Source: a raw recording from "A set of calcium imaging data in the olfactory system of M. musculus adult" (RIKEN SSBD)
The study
The authors use in vivo two-photon GCaMP imaging at several levels of the adult mouse olfactory system, comparing activity during nasal airflow (natural breathing, artificial sniffing or continuous flow) and during odors at several dilutions.

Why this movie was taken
It is one of a series of trials with guaiacol or acetophenone under periodic or continuous airflow. This trial is guaiacol 1:1000 with continuous airflow in place of sniff pulses (inferred from file labels; the odor itself may be pulsed). The cells are mitral/tufted cells, inferred to be dendrites in glomeruli; GCaMP variant not recorded. Both panels show the same 509 x 24 µm strip, 0.66 µm per pixel. Top: fluorescence in gray, lightly smoothed. Bottom: dF/F against the mean of 47-52 s, blurred 4 µm: black no change, red +30%, yellow +80%, white +150% or more, blue -25%, cyan -50%. The 207 frames are 0.106 s apart, each the mean of 3 scans, covering 47.0-68.8 s of a 76 s recording. Stimulus times are not recorded; odor onset near 54 s is inferred from other sampled trials. No motion or bleaching correction; a single narrow plane. The trial was not selected for its content and may be uneventful.

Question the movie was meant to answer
Does fluorescence in this strip change around the odor period under continuous airflow, and if so where, when and in which direction?

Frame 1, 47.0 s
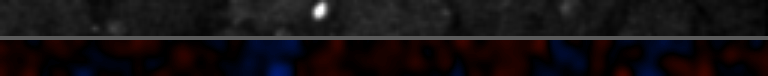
Mitral and tufted cells, the output neurons of the olfactory bulb, are at rest here before the inferred odor onset near 54 s. In the mouse, each typically sends one apical dendrite into a single glomerulus, where it branches into a tuft and receives glutamate from sensory axons sharing one odorant receptor. Periglomerular and short-axon cells inhibit those axons and tufts, so an odor can raise activity in some glomeruli and suppress it in others. GCaMP reports the calcium that enters during spikes and synaptic drive, lagging and smoothing both.

Airflow matters because many olfactory sensory neurons also respond to mechanical pressure, and sniffing normally packages input into rhythmic bursts. Continuous flow removes that pulsing, so this trial asks how the cells respond to guaiacol without it.

The neuropil is dim and fairly even, as expected of fine dendrites with low resting calcium, and its small, patchy departures from baseline look like noise or slight tissue movement rather than a glomerulus-sized response. One compact body, about 10 µm across, is far brighter yet close to its own baseline; it is probably a soma or thick process with abundant GCaMP, high resting calcium or autofluorescence, so brightness alone does not mean it is active.

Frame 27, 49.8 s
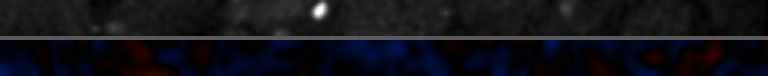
One patch of neuropil, about 50 µm wide and beside the bright compact body, probably has a brief burst of spontaneous activity, well before the inferred odor onset. Its GCaMP signal flickers up about 5% at 48.2 s, is about 5% below baseline at 48.4 s, then averages 6-9% above it from 48.6 to 49.0 s, with its brightest part near +15%. It is back by about 49.2 s and no longer raised at 49.8 s.

The rise fills a slightly brighter stretch of neuropil while neighbouring tissue stays near baseline. That suggests tufts in one glomerulus acting together, and the earlier dip there at 47.0 s may have been part of the same fluctuation rather than noise. In other bulb recordings, external tufted cells burst spontaneously [PMC5776129] and glutamate spillover and gap junctions synchronise cells sharing a glomerulus. Airflow-driven input is also possible. The small landmarks hold position, making sideways movement unlikely, but a brief focus shift remains possible. Elsewhere only weak flicker appears, so a later odor response must outlast or exceed this fluctuation.

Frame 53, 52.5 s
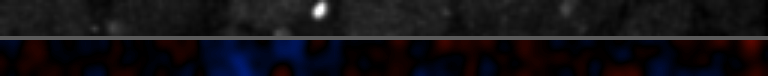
The same glomerulus-sized patch of neuropil beside the bright body keeps firing, which strengthens the case that its tufts act as a unit with ongoing activity of their own. Its GCaMP signal rises weakly, by about 4%, at 49.9-50.0 s, sinks to about 10% below baseline at 50.4 s, is about 6% above it at 51.0-51.1 s, 7% below at 51.6 s, about 3% above at 52.0 s and low again at 52.5 s. Neighbouring neuropil shows only weak flicker, and the small landmarks stay put, so a whole-field movement is unlikely.

Counting from the rise near 48.8 s, the peaks come roughly once a second. That slow, uneven tempo fits bursting external tufted cells, though breathing-linked input remains possible. The low phases need not mean inhibition: the baseline averages in the active phases, so it sits above this patch's quiet level. All this precedes the inferred odor onset, so none of it should be credited to guaiacol.

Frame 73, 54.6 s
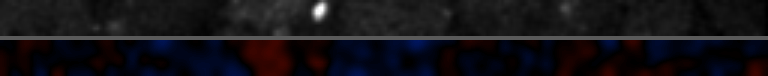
The same glomerular patch beside the bright body keeps fluctuating, and nothing yet stands out as a guaiacol response. Its GCaMP signal goes from low at 52.5 s to about 4% above baseline at 52.8 s, falls to about 5% below at 53.1 s, is barely raised at 53.6 s, dips 8-10% at 54.0-54.1 s and is up about 4% again by 54.6 s. The last rise, about 25-35 µm wide, follows the inferred odor onset but is no larger than the earlier ones, so ongoing bursting of its tufts explains it as well as odor does; only a larger or sustained rise would separate the two.

The rises still come at roughly 0.8-1 s intervals. Irregular tufted-cell bursting fits, and so would breathing-linked input. At the far end of the strip another glomerulus-sized patch dims about 9% for a frame or two at 52.9 s, perhaps a brief lull in its own resting activity.

Much of the strip dims by 2-4% around 53.7-54.3 s, then largely recovers. Such a brief, weak change crossing many glomeruli is probably noise or a small focus shift; widespread inhibition is possible but unsupported.

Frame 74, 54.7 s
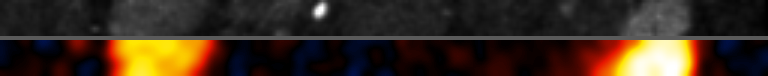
Two glomeruli about 330 µm apart switch on together within one 0.1 s frame, and this is the first change here that looks like a guaiacol response. Their mitral and tufted dendrites jump from near baseline to roughly +75% in one and about +140% or more in the other, many times the earlier fluctuations, while the neuropil between them barely changes. A focus shift would hardly spare that tissue and the bright body.

Sensory axons carrying guaiacol-sensitive receptors probably released glutamate onto both sets of tufts, driving a synchronous burst of spikes and calcium entry. Neither glomerulus pulsed rhythmically before this, so the abrupt start probably reflects odor reaching the nose abruptly; it does not show whether that odor comes as a steady stream or as pulses, and one burst cannot yet show whether the response lasts.

The stronger glomerulus grades into a weaker flank on one side, perhaps thinner tuft or out-of-focus signal. The patch that burst earlier returns to near baseline, supporting activity separate from this odor response.

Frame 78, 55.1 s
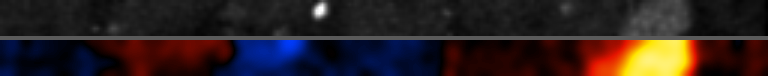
The two responding glomeruli part ways: one ends its burst almost at once while the other stays active longer. The weaker one peaks near +90% at 54.8 s, then drops to about +10% by 55.1 s, so its mitral and tufted cells probably stopped most of their firing, with calcium clearance and the indicator setting the decay. The stronger one holds near or above +150% until about 55.0 s and is still near +100% at 55.1 s, which suggests stronger or longer receptor input, or simply a larger calcium load.

If air and odor are still flowing, the short burst points to rapid inhibition by periglomerular cells or fading sensory drive. A brief odor pulse or breathing-linked input could do the same.

The earlier bursting patch sinks about 10% below baseline as the burst fades, near 20% at its darkest, and neuropil beyond the bright body sinks about 5%. Its glomerulus-like edges fit lateral inhibition, but similar lows preceded the odor response, so a quiet phase between bursts remains possible.

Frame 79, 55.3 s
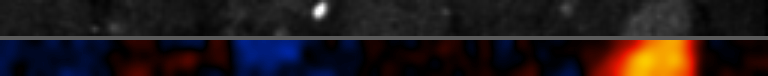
The stronger glomerulus is now winding down too, so neither responder has sustained its first burst. Its GCaMP signal falls from about +100% to roughly +60% in one 0.1 s frame. Calcium clearance and indicator decay could account for that even if its mitral and tufted cells have nearly stopped firing. The weaker glomerulus is back near baseline.

The flank of the stronger glomerulus fades proportionally more, from about +20% to under +10%. Out-of-focus light from the same tuft should fade in step with the core, so the flank more likely holds other dendrites with a smaller or shorter response, though noise limits that comparison.

Neuropil beyond the bright body recovers to baseline, but the patch between that body and the weaker responder, the same one that fluctuated before odor, stays about 9% low. This narrower dip fits one glomerulus being quiet or inhibited, and weakens the case for broader lateral inhibition.

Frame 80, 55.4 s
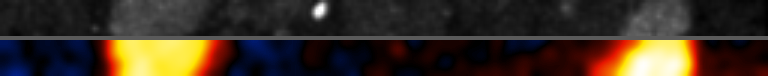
Both guaiacol-responsive glomeruli fire a second burst together, about 0.6 s after the first, so the earlier fading was a pause rather than the end of the response. Within one 0.1 s frame, the weaker one's mitral and tufted dendrites go from near baseline to about +100%, at least matching their first peak, and the stronger one's climb from roughly +60% to about +130%, partly on calcium left from the first burst.

This weakens my earlier suggestion of fading sensory drive, at least as lasting adaptation. Bursts that coincide twice in glomeruli 330 µm apart suggest a shared clock, probably pulsed odor or breathing-linked input to the sensory axons. The gap is close to the 0.6 s artificial sniff used in a companion trial, which leans toward pulses from the apparatus, but one interval does not establish a rhythm. Independent bursting in each glomerulus would rarely align, though coordinated bulb circuitry is possible.

The stronger glomerulus's flank rises again too, while the low patch beside the weaker one moves back toward baseline, so any inhibition there is not immediately deepened.

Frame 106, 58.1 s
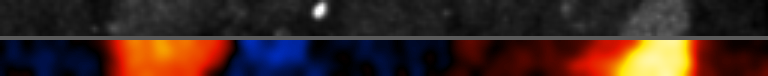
Both guaiacol-responsive glomeruli are driven by one steady clock: after the second burst peaks at 55.5 s they fire four more paired bursts, near 56.0, 56.6, 57.3 and 57.9 s, about 0.60 s apart. The weaker one's mitral and tufted dendrites swing between about +25-40% and +120-140%, the stronger one's between about +50-60% and above +150%. Each new drive arrives before the last calcium load clears, which leaves a raised floor. At 58.1 s both are falling together.

The stronger glomerulus now rises up to about 0.1 s after the weaker one. The tempo equals the 0.6 s artificial sniff of a companion trial and recurs in another guaiacol trial under continuous flow. Pulses from the apparatus, probably of odor, are therefore likelier than breathing, which would rarely match it, though no stimulus trace confirms this.

The patch between the weaker responder and the bright body stays about 8% low on average and no longer rises above baseline. That revises my view of a brief dip: sustained suppression, or loss of its ongoing activity, is now likelier. Neuropil beside the stronger responder's flank rises about 15% at 55.8 s, as the core fades, then stays about 5% raised, perhaps a weak, differently timed response.

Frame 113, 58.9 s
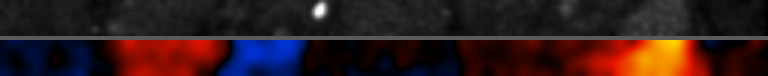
Both guaiacol-responsive glomeruli fire another strong burst, on the same 0.6 s beat and slightly out of step. In the one I have called weaker, GCaMP signal climbs from about +20% at 58.2 s to +65% at 58.3 s and about +125% at 58.4 s, close to its earlier peaks. The stronger one is still falling at 58.3 s, then jumps from about +50% to +130% and peaks near 58.5 s. A shared, probably pulsed, odor drive could reach them with different delays, through differences in receptor activation or local inhibition. In other work, glomeruli responding to the same odorant also start at different latencies after one inhalation, already in their glutamate input [PMC8059884].

By 58.9 s they are back near +20% and +60%, so their mitral and tufted cells probably cut firing sharply after each burst. A nearly full-sized burst over 3.5 s after the first argues against strong adaptation.

The intervening low patch stays about 10-15% down throughout, which fits sustained suppression rather than inhibition renewed by each burst.

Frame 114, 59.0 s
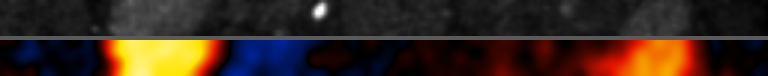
The weaker guaiacol-responsive glomerulus fires again, this time without the stronger one so far. Its mitral and tufted dendrites go from about +20% to nearly +100% within one 0.1 s frame, across roughly 70 µm and with a steep border on the outer side. That points to near-synchronous calcium entry throughout one glomerulus's tufts rather than spread from a single point. Meanwhile the stronger glomerulus is still fading slightly, near +55-60%, as expected if its firing has paused.

This onset comes about 0.6 s after the last one, on the same beat as the earlier bursts, which favours a recurring external drive. The weaker glomerulus also led the previous burst, so the stronger one may simply be late again; if it stays silent, local inhibition or independent bursting becomes likelier.

The adjacent low patch stays about 10% down, not visibly deepened by its neighbour's burst.

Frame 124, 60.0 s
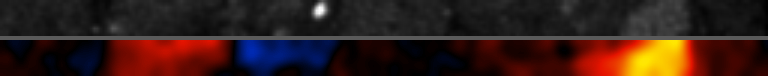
Both guaiacol-responsive glomeruli complete two more bursts, and the stronger one proves late rather than silent. Its mitral and tufted dendrites go from about +55% at 59.0 s, when the weaker glomerulus is already near +100%, to about +145% at 59.1 s. This supports a shared drive with a lag of about 0.1 s, and weakens the independent-bursting alternative from my last note. The first two bursts began almost together, so the lag has grown during the odor, perhaps as sensory input to one glomerulus adapts or local inhibition builds.

Both fade by 59.5 s, to about +30% and +50%, then are high together again at 59.7 s, 0.6 s after the previous burst. Every burst since the second has kept that spacing to within a few hundredths of a second, about 1.7 per second. Breathing would seldom be so even, and this is the artificial-sniff tempo, so pulsed odor from the apparatus is the likelier pacemaker; no odor or breathing trace is available to settle it.

By 60.0 s the weaker glomerulus is near +20% and the stronger near +70%, consistent with paused firing and calcium clearance. The adjacent patch stays about 10-15% low through both bursts, again fitting sustained suppression.

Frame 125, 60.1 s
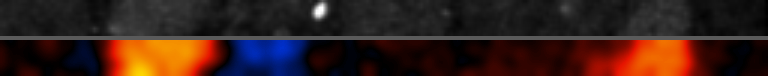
The weaker guaiacol-responsive glomerulus starts another burst while the stronger one is still winding down. Its mitral and tufted dendrites go from about +20% to nearly +60% within one 0.1 s frame, across most of the tuft at once, whereas the stronger glomerulus falls from about +70% to +45%. Tissue movement would not easily produce opposite changes in the two while the bright body holds still. The weaker glomerulus has led by up to about 0.1 s in recent bursts, so the sensory axons serving it are probably driven past threshold slightly earlier in each cycle, or local inhibition delays the other.

The rise begins 0.6 s after the previous one began, exactly on the established beat, so there is no sign of the drive speeding up, slowing down or wandering as breathing can.

The neighbouring low patch stays about 12% down, within its usual flicker.

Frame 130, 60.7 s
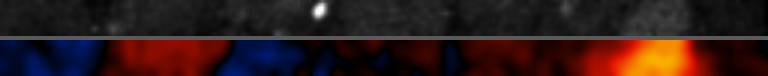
Both guaiacol-responsive glomeruli complete another burst, the tenth, with the weaker one leading and the stronger one about 0.1 s behind. The weaker one's mitral and tufted dendrites peak near +120% at 60.2 s; the stronger one's climb from about +45% to +120% in that frame, then reach +150% or more at 60.3-60.4 s. The gap from the last burst is again 0.6 s, supporting a regular, probably externally pulsed, drive.

The weaker glomerulus then falls from about +100% to +35% in 0.2 s, so calcium clearance and GCaMP decay can be fast there. The stronger one also declines straight after its peak, only a little more slowly; its apparent plateau comes from the display reaching its ceiling. A later start and a larger calcium load therefore explain its lasting signal, still near +60% at 60.7 s, without prolonged firing.

The adjacent low patch eases almost to baseline at 60.5-60.6 s, while its neighbour fades, then partly sinks again. Stray light from the weaker burst would have peaked earlier, so its suppression may be less steady than I described, though the change is small.

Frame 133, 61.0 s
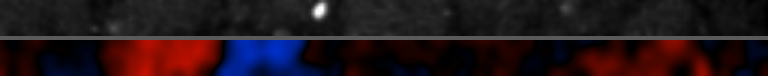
The stronger guaiacol-responsive glomerulus falls almost silent, losing the raised calcium floor it has held since its first burst. Its mitral and tufted dendrites drop from about +60% to +33% in one frame, then to roughly +10% by 61.0 s. This decline follows the same course as the fall after each earlier burst, simply running on because no new burst interrupts it. The earlier +50-60% floors therefore need no continued firing: calcium clearance and indicator decay cut short by the next input explain them.

The weaker glomerulus, which usually leads, falls to about +10% and then rises only to about +20% by 61.0 s, too little to call a burst. The next beat was due to begin near 60.7 s and has not appeared. After ten evenly spaced bursts, a skipped beat suggests the drive is ending, perhaps as odor stops; the next second should help decide.

The adjacent low patch sinks again, from about 7% to 14% below baseline, although both neighbours are quiet. Its suppression evidently does not need an ongoing burst in either responder.

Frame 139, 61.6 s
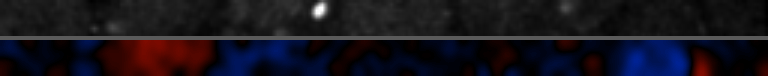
Guaiacol-evoked bursting has stopped in both glomeruli: about 1.4 s after the weaker one's last peak, more than two full beats, neither has fired again. That answers my question at 61.0 s in favour of the drive ending. The ten bursts span about 6 s, and odor responses in companion trials end at nearly the same time, so the odor delivery probably stopped.

The two recover differently. The stronger glomerulus goes from slightly raised at 61.1 s to just below baseline by 61.2-61.3 s and about 10% below by 61.6 s across roughly 45 µm, while a narrow strip at its outer edge stays weakly raised. Its mitral and tufted cells probably lost even their resting activity, through reduced sensory input, lingering local inhibition or hyperpolarisation after strong firing. The weaker one keeps about +10-15%, suggesting residual weak firing or slow calcium clearance.

The adjacent low patch recovers from about 14% down to near baseline at 61.4-61.5 s, then slips about 6% below. This fits odor-linked suppression lifting, although renewed spontaneous activity could also explain it.

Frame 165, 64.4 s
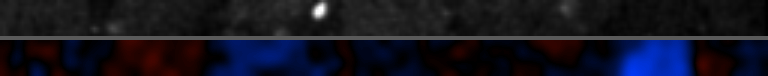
The stronger guaiacol-responsive glomerulus settles into lasting suppression after its bursts. Its mitral and tufted dendrites deepen from about 10% below baseline at 61.6 s to 15% below by 62.0-62.6 s, then hold at 16-18% below through 64.4 s across roughly 45 µm. The sharp borders and stable neighbours argue against a focus shift. A drop lasting nearly 3 s is long for one burst's afterhyperpolarisation, so lingering inhibition of the sensory axons or tufts, or depressed resting input, is likelier; in related work, suppressed mitral/tufted calcium nearly always went with suppressed glutamate input [PMC8059884]. Bleaching is unlikely, because this glomerulus drops the same way in companion guaiacol trials and yet starts every trial near its usual brightness. The narrow outer strip stays weakly raised, so it probably holds different dendrites.

The weaker glomerulus instead eases from about +11% to a few percent above baseline, without rebursting or undershooting, consistent with weak residual firing or slow calcium clearance. The low patch beside it dips to about 15% below at 61.8 s and then stays mostly 5-10% down, so my suggestion at 61.6 s that its suppression was lifting was premature: it outlasts the bursts.

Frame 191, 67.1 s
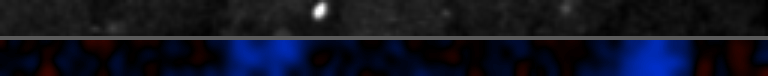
The two guaiacol-responsive glomeruli now rest in different states. The weaker one finishes its slow recovery: its GCaMP signal fades from a few percent above baseline to patchy flicker around it by 66.2-67.1 s, so any residual firing or leftover calcium has probably gone. The stronger one stays about 15-17% below baseline across roughly 45 µm, easing only slightly, some 5.5 s after its undershoot was established. No burst returns in either, so lasting inhibition or lost resting input still fits.

The low patch beside the bright body behaves differently. It rises from about 10% below baseline to near it at 65.0-65.3 s, is about 8% low again at 65.7 s, reaches baseline briefly near 66.2-66.3 s and sinks to about 12% below by 67.1 s. Weak, irregular activity has therefore returned on a low quiet level, rather than steady inhibition. The same patch also averaged 6-7% low during odor in two companion guaiacol trials, so odor-linked suppression is plausible, but its recovery here is uneven. A small focus contribution remains possible.

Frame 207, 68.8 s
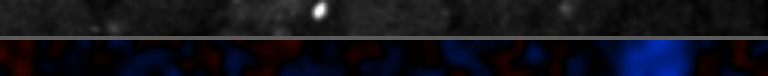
The low patch beside the bright body regains its fluctuating activity, which weakens the case for lasting odor-linked suppression there. Its GCaMP signal bottoms out about 15% below baseline at 67.4-67.5 s, rises a few percent above it by 68.1 s, falls about 10% below at 68.3-68.5 s, and is back around baseline at 68.8 s. The stronger glomerulus and bright body change little, so a strip-wide focus shift is unlikely. Irregular tufted-cell bursting or breathing-linked input fits, and a baseline averaged over active periods would make quiet phases look negative.

The stronger responder is still about 12% low, over 7 s after bursting stopped, having eased from 16-18% low; a partial recovery like this favours lingering inhibition or lost resting input over bleaching. The weaker one stays near baseline.

So this trial shows ten evenly spaced bursts in two glomeruli from 54.7 s to about 60.5 s despite continuous delivered flow, then a prolonged decrease in one. The 0.6 s spacing points to pulsed odor, but odor and breathing traces are needed to confirm what timed it.

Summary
Mitral and tufted cells receive input from sensory axons in glomeruli, while local interneurons inhibit both axons and tufts. GCaMP reports the resulting calcium, smoothed in time. Before odor, one patch about 50 µm wide beside the bright body fluctuated by 5-10% roughly once a second (48.8, 51.1 s), probably through spontaneous tufted-cell bursting. At 54.7 s, two glomeruli about 330 µm apart switched on together and fired ten bursts until about 60.5 s. The first gap was about 0.65 s and the rest 0.60 s. The two began together, but the weaker glomerulus came to lead by about 0.1 s. Nearly full-sized late bursts argue against strong adaptation. The spontaneously active patch averaged about 9% low during this period, then fluctuated again. By 61.6 s bursting had stopped. The weaker responder returned to baseline by 66-67 s, while the stronger fell 16-18% below it, easing to about 12% by 68.8 s. Inhibition or lost resting input explains that better than bleaching.

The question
Yes, fluorescence clearly changes, in place, time and direction: two glomeruli rise from 54.7 s, peaking near +140% and above +150%, and stay active until about 60.5 s (see 54.7 and 58.4 s; fading at 61.0 s). Another guaiacol trial under continuous flow repeats this in the same places. The patch between the weaker responder and the bright body is low during odor here and in two companion guaiacol trials, so odor-linked suppression is likely, though small and mixed with its own fluctuation. The stronger responder is later below baseline (68.8 s). Guaiacol is the likely cause of the rises, but stimulus times are inferred and there is no air-only trial. Continuous flow did not remove the rhythm during odor, probably because the odor itself was pulsed.

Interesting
1. The bursts keep a 0.60 s beat despite continuous delivered flow. That equals the artificial sniff in the companion periodic trial, where the weaker glomerulus especially also followed air alone; here neither pulsed at that beat before odor. Pulsed odor is therefore the likeliest pacemaker. Breathing is less likely, and other artificial-inhalation work bypasses the nose by tracheotomy [PMC6597857]. I am confident of the rhythm, fairly confident it is external. Record odor and nasal pressure, and shift the pulse interval.

2. The stronger glomerulus's lag grows from nothing to about 0.1 s over the bursts, here and in the repeat trial. Sensory adaptation or building local inhibition could create a glomerulus-specific phase. In other work onset latency already differs between glomeruli in their glutamate input [PMC8059884]. I am moderately sure, because frames are 0.1 s. Image faster, with glutamate sensors on the tufts, and block GABA receptors locally.

3. The stronger responder stays 12-18% low for over 7 s after bursting. It starts each companion trial near its usual brightness, so the loss is reversible; an inhibitory or synaptic after-effect could limit its next response. I am confident of the decrease, unsure of its cause. Test a second odor pulse during the low period, with a calcium-insensitive reference.

